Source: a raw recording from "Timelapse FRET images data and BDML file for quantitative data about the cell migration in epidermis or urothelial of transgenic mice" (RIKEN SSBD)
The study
Intravital two-photon imaging compares cell movement in ear epidermis and bladder urothelium of anaesthetised adult mice expressing the ERK sensor EKAREV. Tissue is unwounded, needle-wounded (skin) or laser-ablated (bladder); some wounded mice received the MEK inhibitor PD0325901.

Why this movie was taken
It is one of several needle-wounded ear recordings with the inhibitor, alongside one without drug. The sensor is cytoplasmic (EKAREV-NES), so nuclei are dark. Grey is the CFP channel alone, so brightness does not report ERK activity. A 29-gauge needle wound was made about 2 h before imaging (paper protocol). PD0325901 (5 mg/kg) was injected intravenously during imaging, at an unknown frame; the protocol implies about 3 h after wounding, unconfirmed here. 73 frames, about 10 min apart, 0 to 710 min (times may be off by up to 10 min); 0.956 µm/pixel, field about 490 µm wide. Each frame is one optical plane; focus varies, so the layer in view and brightness can change for optical reasons. Frames are not aligned; whole-field jumps can be animal or stage motion.

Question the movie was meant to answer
How do epidermal cells around a needle wound move, if at all, when a MEK inhibitor is given during imaging?

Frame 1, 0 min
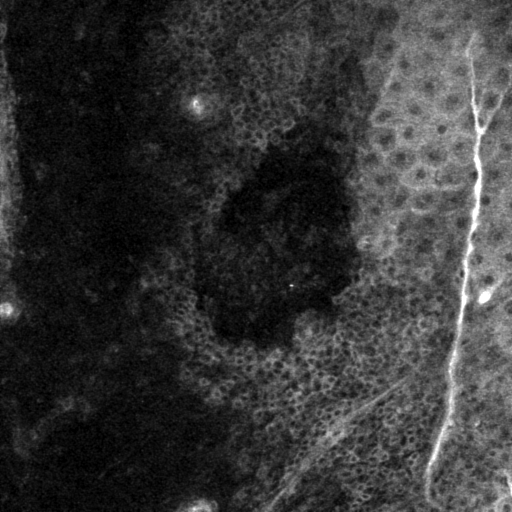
Mouse ear epidermis is a thin stratified sheet: basal keratinocytes divide on the basement membrane, and their daughters enlarge and flatten as they rise to form the barrier. After a puncture, keratinocytes around the gap normally loosen their attachments and crawl in as a connected sheet. In wounded epidermis, other work describes ERK activity spreading outward from the wound edge while cells move toward it. PD0325901 blocks MEK, the kinase that activates ERK, so the experiment tests whether this movement depends on MEK-ERK signalling.

About 2 h after the puncture, the epidermis is still open. The gap, roughly 140 by 200 µm, lacks recognisable sensor-filled keratinocytes and probably exposes dermis or clot. The optical plane cuts the tilted skin at several depths: small, packed cells, probably basal, border the wound below and above, while broad, differentiated suprabasal cells lie along its right flank. The dark tissue to the left is probably dermis beneath the epidermis, so that side of the margin is less certain.

The lower margin is ragged, and its cells remain compact and rounded, without obvious stretching toward the gap. One frame cannot show whether they are already migrating. The drug has probably not yet been given, making this the likely pre-inhibitor starting point.

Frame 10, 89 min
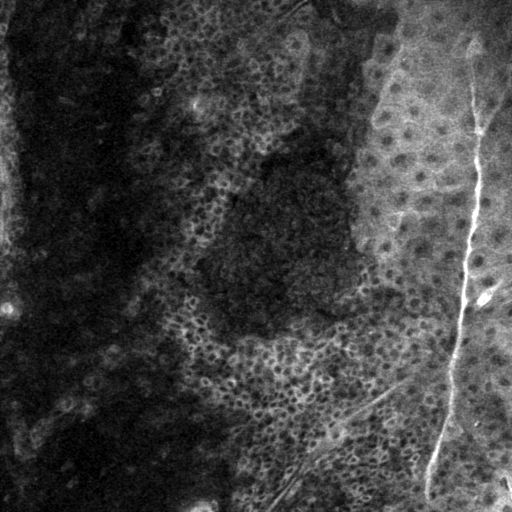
The basal sheet is already creeping toward the wound, though the epidermis has not closed the gap after an hour and a half. Small keratinocytes below and to the left move roughly 2 to 4 µm inward, and those above about 2 µm, so the shifts converge on the hole from three sides. That is too little to see as an advancing edge, and the smoother lower margin could still be partly sharper focus. The broad suprabasal cells on the right flank keep their positions and neighbours, so this layer is essentially stationary. In undrugged scratch wounds of mouse back skin, basal cells also set off at once as a sheet while suprabasal cells stay put [PMC7723264], so a still upper layer does not by itself mean that migration is blocked.

The left margin is now clearer: a narrow band of small, probably basal cells borders the gap. Inside, the haze rises without resolving into cell outlines, so it is not evidence of resurfacing.

If the protocol timing holds, PD0325901 arrived around 60 min, within this interval. The creep is equally slow before and after, so its slowness cannot be credited to MEK inhibition; keratinocytes may simply be in the slow early phase of the response.

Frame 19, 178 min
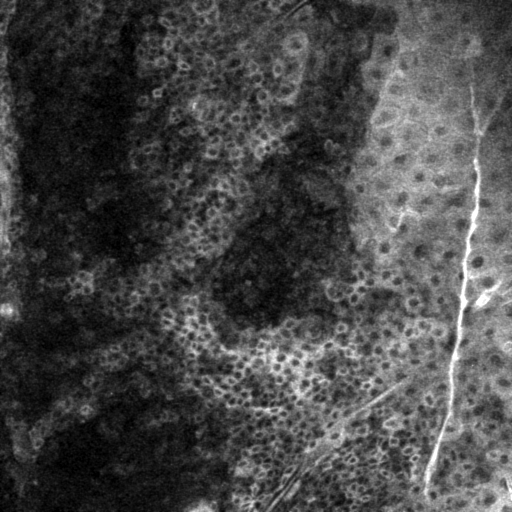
The basal sheet is now moving inward together, faster than before, though the gap stays open. Keratinocytes along the left margin travel roughly 3 to 7 µm toward the hole in this interval and those below about 3 to 6 µm, while cells some 35 to 80 µm behind the left edge follow more slowly. Movement that fades with distance from the edge is what a cohesive sheet would show when its front cells pull on their neighbours or the cells behind push. The compact cluster at the lower left joins this flow, by about 3 to 4 µm. The right suprabasal cells stay in place, so the motion belongs to the small, probably basal cells.

More small cells also fill a strip one to three cells wide that was empty on the left. From about 120 min a hazy fringe appears ahead of the margin, and some of it resolves into cell outlines. Such a fringe could be low, spreading front cells on the wound bed. The strip is wider than the tracked cells travelled, and cells also emerge on the side away from the wound, so part of this visible gain is probably a change in optical plane.

If PD0325901 was given around 60 min, the sheet speeds up under drug. Inhibition could be incomplete, the injection later, or this movement ERK-independent; the frames cannot distinguish these.

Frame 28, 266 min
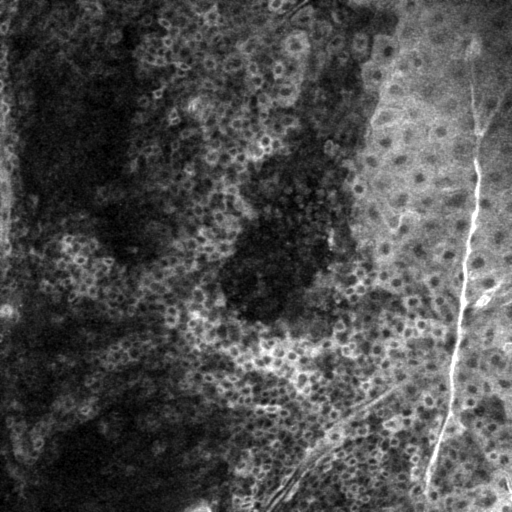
The keratinocyte sheet reaches its fastest pace so far, with several rows moving toward the wound together. Cells at the left margin travel roughly 7 to 15 µm during this interval, at about 4 µm per hour across the near-margin rows, and cells 35 to 80 µm behind them follow at 2 to 3 µm per hour. Cells below advance about 4 to 5 µm. The flow converges on the gap and fades with distance, as in collective migration of a basal layer. The right suprabasal cells keep their positions and neighbours, so the small cells are probably sliding beneath or beside a static upper layer, as described in undrugged scratch wounds [PMC7723264].

On the left margin, a pointed group of cells reaches roughly 15 µm farther into the gap by about 237 min, then gains little. A dim fringe ahead of the compact cells at the lower right may be thin front cells. The edge is sharper too, and more cells again emerge far left, away from the wound, so changing focus adds to the apparent gain at the edge; it would not readily carry whole rows of cells in converging directions.

Within the upper gap, small rounded bodies without clear dark nuclei become distinct from about 237 min. They could be leukocytes entering the wound, as neutrophils do within hours in other skin wounds, or cell debris; they are not a keratinocyte sheet.

If PD0325901 is on board, it has not stopped collective movement.

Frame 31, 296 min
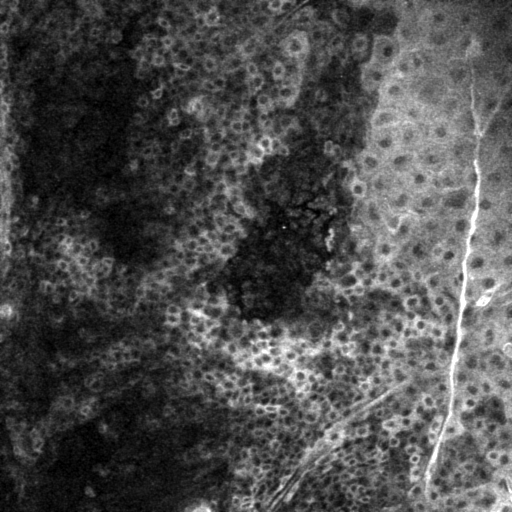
The material filling the wound is reorganising while the keratinocyte sheet keeps creeping in. The small rounded bodies in the upper gap were separate at 266 min; they crowd into irregular clumps by about 286 min, and by 296 min branching dark fissures divide them into larger patches. This could be clot or exudate, with trapped cells or debris, contracting or drying into a scab. Leukocytes clustering, as neutrophils do in other wounds, would also explain the clumping, but less readily the crack-like fissures. A small focus shift may contribute, although the neighbouring suprabasal cells look much the same. Without regular outlines or clear dark nuclei, these patches are still not new epidermis.

The pointed group on the left margin makes no clear further gain, and the lower edge looks much as before. The small cells nevertheless move about 2 to 3 µm inward on the left and 1 to 3 µm below in these thirty minutes, close to the pace of the preceding hour. Migration has therefore not paused; the distance is simply too short to show at the edge. The right suprabasal cells keep their positions and neighbours.

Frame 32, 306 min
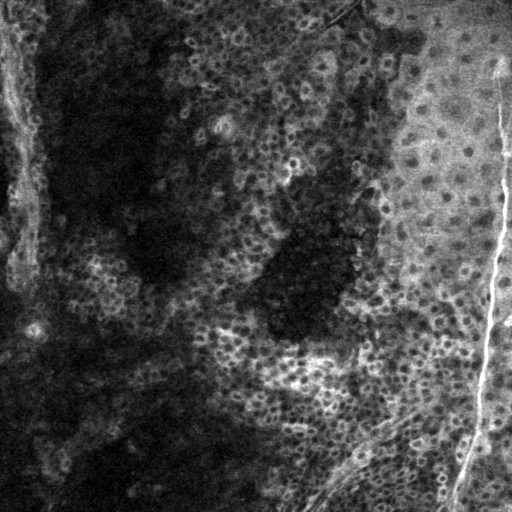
The keratinocyte sheet has not measurably advanced in these ten minutes. The whole field shifts by about 30 µm, but once that is allowed for, the pointed group on the left margin and the lower margin sit within about 5 µm of their earlier places, and the right suprabasal cells keep their neighbours.

The fissured patches in the upper gap have largely vanished as the tissue shifted. Clot or scab would hardly dissolve that fast, so the optical plane has probably moved, perhaps slightly deeper, beneath a superficial crust. This weakens my earlier reading that contraction or drying made the fissures within 30 minutes; much of that change may have been focus.

At the lower right, the dim fringe now resolves into small cells with dark nuclei, supporting the idea that keratinocytes already lay there rather than arriving now. A few faint ring-shaped cells also show at the upper gap border, but their identity is uncertain. None of this tests the inhibitor.

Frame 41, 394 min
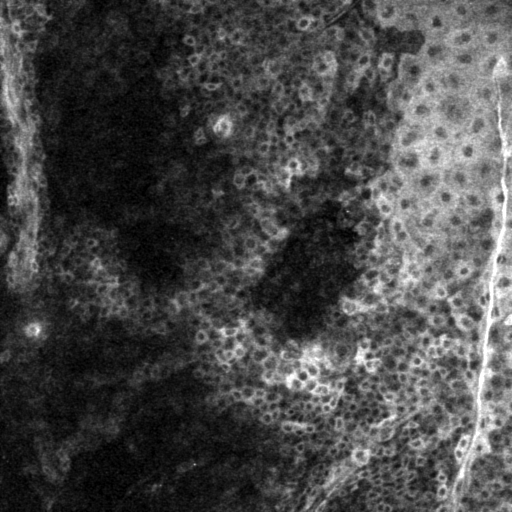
The basal sheet keeps flowing toward the wound while parts of its edge hold still, and the gap also shortens at its upper end. Small keratinocytes on the left and below move roughly 4 to 10 µm inward in these 90 minutes, with slower movement behind them, so the flow still involves several rows. Yet the pointed left group gains only about 2 µm and the lower edge advances slightly. Rows that move toward a nearly fixed edge must crowd, thin out of the plane, or slip beneath it. In undrugged scratch wounds, basal cells similarly move in as a sheet and then jam at the wound edge before entering the bed [PMC7723264]; jamming is a plausible reading here.

Between about 335 and 375 min, dim tissue with faint ring-shaped outlines becomes visible between the left and right flanks at the upper end, and by 394 min the dark gap is roughly 20 to 30 µm shorter. Where two edges already lie close, a thin layer of front cells could join them. Focus could explain much of this bridge: small, probably basal cells now show where broad suprabasal cells bordered the right flank, suggesting a slightly deeper plane there. Farther right, suprabasal cells keep their neighbours and stay in place.

The stalled edge alone is therefore no measure of migration, and the continuing flow shows that any MEK inhibition has not abolished it.

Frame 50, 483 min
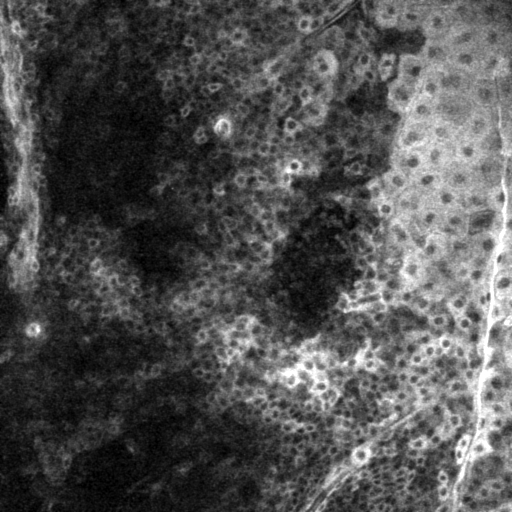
The wound keeps narrowing slowly and unevenly, with the sheet still following. Its lower-left side gains most: dim, grainy tissue lies roughly 15 to 20 µm farther into the gap by 483 min, mainly after about 434 min. Small keratinocytes just behind this tissue move about 5 to 9 µm toward the gap, and those below the wound roughly 2 to 5 µm. The pointed left group gains only about 2 µm, and landmark cells above the wound now hold position. So the dim tissue may be the thin front of a moving sheet, advancing somewhat faster than the rows behind it, although few clear nuclei identify it as keratinocytes. Farther back the movement has dropped to about 1 µm per hour, so the flow is retreating to the rows nearest the wound.

On the lower-right margin, a long, bright-edged outline, perhaps one stretched cell or several in line, becomes distinct from about 424 min. It points toward the gap, as migrating cells often do, yet its tip does not advance, so its shape is not evidence of crawling.

Broad suprabasal cells reappear on the right flank, suggesting a shallower plane there. The upper bridge nevertheless persists, making a purely focal origin less likely. Any inhibition is therefore not a complete block on closure, although ERK activity and drug effect remain unmeasured here.

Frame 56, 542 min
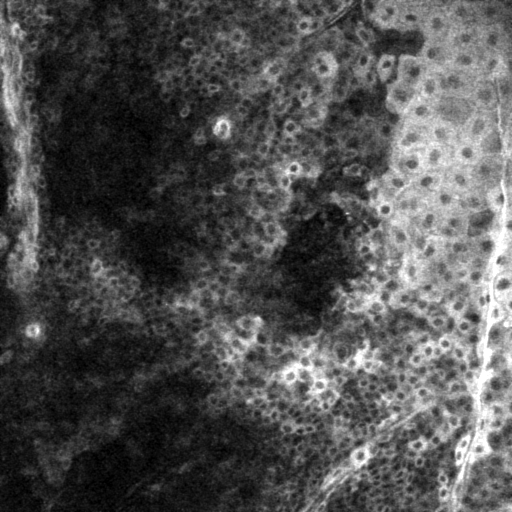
The basal sheet still creeps inward this hour, but only close to the wound, and the gap stays open. Small keratinocytes at the lower left move roughly 3 to 7 µm and those below about 3 to 4 µm, while cells farther back move a micrometre or less. The pointed left group holds within about 2 µm, and the right suprabasal cells keep their positions and neighbours. The dim lower-left tissue persists and may fill a further 5 to 10 µm, but its vague border makes that uncertain and few clear nuclei identify it as epidermis.

The most visible change is at the lower right. The long outline breaks up between about 503 and 513 min, and by 542 min a cluster of small cells with dark nuclei occupies its place. It was therefore probably several cells in line, or their overlapping borders, rather than one stretched migrating cell. The cells may have rearranged, but a small focus shift could also expose them, and the cluster's front does not advance.

The upper bridge remains, so the earlier narrowing has not reversed. A flow that is shrinking toward the edge would fit weakening migration under MEK inhibition, but crowding at the margin could also produce it.

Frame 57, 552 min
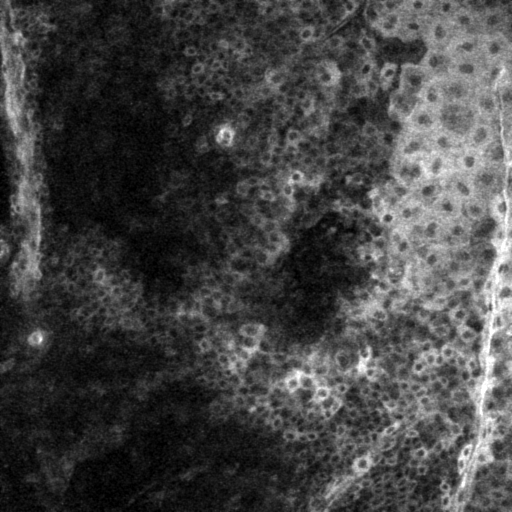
The epidermis shows no measurable closure in these ten minutes. The whole field moves by about 8 µm, but wound-edge and distant cells shift together, as tissue or stage motion would produce. Once that is allowed for, the pointed left group, the lower margin and its small dark-nucleus cells hold within about 5 µm, and the right suprabasal cells keep their neighbours.

At the lower right, a bright patch among the small keratinocytes now looks like a branched outline around a dark nucleus. A cell could have changed shape, but the fold or hair-like streak nearby also fades in the same interval, so a slightly different optical plane is the likelier cause.

The dim lower-left tissue and upper bridge remain, so the narrowed gap does not reopen. Ten minutes of stillness is expected at the slow creep seen earlier and adds no test of MEK inhibition.

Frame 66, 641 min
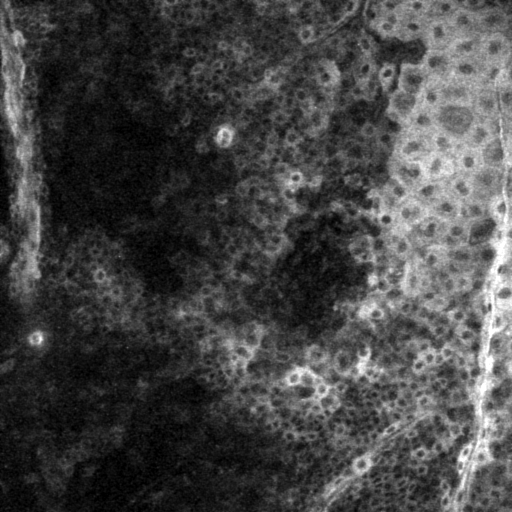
The sheet is slowing, and the wound narrows only slightly. Small keratinocytes at the lower left still move roughly 2 to 5 µm toward the gap in these 90 minutes and those below about 2 µm; near-margin rows on these sides now average 1.5 to 2 µm per hour. Dim tissue covers perhaps another 10 µm of the lower end of the gap, while the pointed left group holds within about 2 µm.

On the right edge, small dark-nucleus cells are distinct by about 592 min. A broader, rounded outline, roughly 20 µm across, replaces them by 631 min and bulges about a cell width into the gap. A spreading front cell could look like this, but so could an enlarged suprabasal cell lying above the small ones. The latter is likelier: the fold at the lower right and the angular border of a large, dim suprabasal cell, both blurred at the start of this interval, sharpen again, suggesting a shallower plane. The right suprabasal cells otherwise keep their neighbours and stay in place.

The upper bridge persists. The one undrugged wound in this series still moved at about 3 µm per hour at this stage, so the slowing here fits suppressed migration under MEK inhibition. With a single control wound and an unknown injection time, site differences or crowding at the margin remain possible.

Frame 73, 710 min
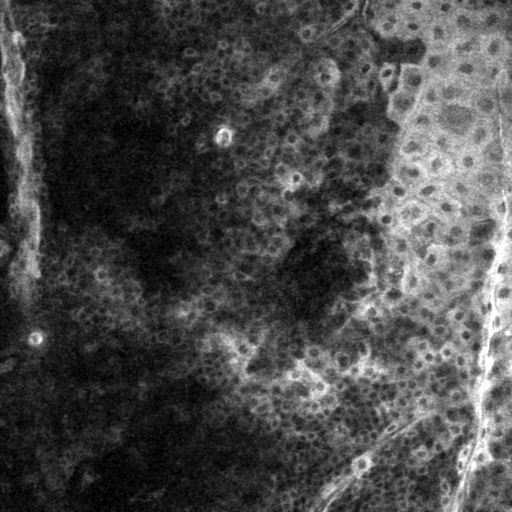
The keratinocyte sheet creeps only slightly in this last hour, and the wound ends unclosed. Small cells at the lower left move roughly 3 to 4 µm and those below 1 to 2 µm, about 1.5 µm per hour across these near-margin rows. The pointed left group holds within about 2 µm, and the right suprabasal cells keep their neighbours. The rounded outline on the right edge persists but does not push farther in, then blurs by 710 min, which fits an overlying cell better than a crawling front cell.

Along the lower-right margin, a thin line about 40 µm long becomes distinct by about 690 min, running toward the lower end of the gap. It could be a drawn-out cell border under tension, or a fold entering focus. The nearby small keratinocytes lose their ring-like arrangement, while a dark notch sharpens beside the lower-left cells; slight rearrangement or refocusing could explain both.

Over nearly 12 hours the dark gap has shrunk from roughly 140 by 200 µm to 80 by 90 µm, part of it possibly focal. Near-margin rows on the left and below travelled about 30 µm meanwhile, so collective movement carried a good share of the closure. The undrugged wound in this series held about 3 µm per hour until its gap had almost filled, whereas this sheet has slowed to about half that with the gap still open. That is consistent with MEK-dependent migration, but one control cannot establish it.

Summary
Keratinocytes reseal a puncture by crawling inward as a connected sheet, and ERK activity spreading from the edge accompanies this in wounded mouse ear skin [PMC4337632]. Here the small, probably basal cells moved that way, slowly, for nearly 12 hours, and the wound stayed open. From the start, cells to the left, below and above converged on the gap at about 1 to 2 µm per hour. Between about 180 and 360 min the near-margin rows on the left and below moved at about 2 to 4 µm per hour, with slower movement behind them. They then slowed to about 1.5 µm per hour by the end, after travelling roughly 30 µm. Parts of the edge behaved differently: a pointed left group gained roughly 15 µm by about 237 min and then held while cells behind kept moving. Dim tissue joined the upper flanks at about 335 to 394 min and persisted; more occupied the lower-left gap after about 434 min, but few clear nuclei identify it as keratinocytes. The right suprabasal cells kept their places and neighbours, as suprabasal cells do in undrugged scratch wounds [PMC7723264]. The dark gap shrank from about 140 by 200 µm to 80 by 90 µm; some of this gain may be cells coming into view as the optical plane changed.

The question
This movie answers partly. With the inhibitor protocol, cells around the wound did move as a converging sheet, faster nearer the edge, and the movement waned without stopping. Comparing 178 with 296 min shows the flow at full pace, 394 min the upper bridge, and 542 with 710 min the late slowing and an open wound. In the undrugged recording, near-margin cells also started slowly, reached about 3 µm per hour by about 240 min, and held that until about 720 min, when the gap had almost filled. Early and peak speeds are therefore similar, and the difference is the late loss of speed here. Another inhibitor recording nearly stopped after about 180 min; a third slowed after about 360 min but sped up again after about 600 min. This fits suppressed migration, but cannot prove that MEK inhibition caused it: the injection frame is unknown, this sheet sped up after the likely injection at about 60 min, ERK activity is not displayed, the wounds differ in shape and site, and there is only one control.

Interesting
1. Rows of cells on the left and below kept moving toward edges that hardly advanced. Crowding, or jamming as described before basal cells enter a scratch wound [PMC7723264], could explain this; so could cells slipping beneath the edge out of the plane. Confidence that the rows moved is high, in the mechanism low. Registered z-stacks with sparse membrane and nuclear labels, with and without drug, would separate these.

2. Small rounded bodies became distinct in the upper gap from about 237 min, clumped by about 286 min, and largely vanished from view by 306 min. They could be leukocytes, debris or clot. Identity is uncertain, and the disappearance is probably focal. A neutrophil reporter, a dead-cell dye and z-stacks would test this.

3. Large, dim, angular cells stood out among the bright right suprabasal cells at 542 and 710 min. They could be differentiating cells losing cytoplasm and sensor as they cornify, or neighbours lying at another depth. Confidence in cornification is low. Tracking them in z-stacks with a nuclear marker, then staining for loricrin, would distinguish these.

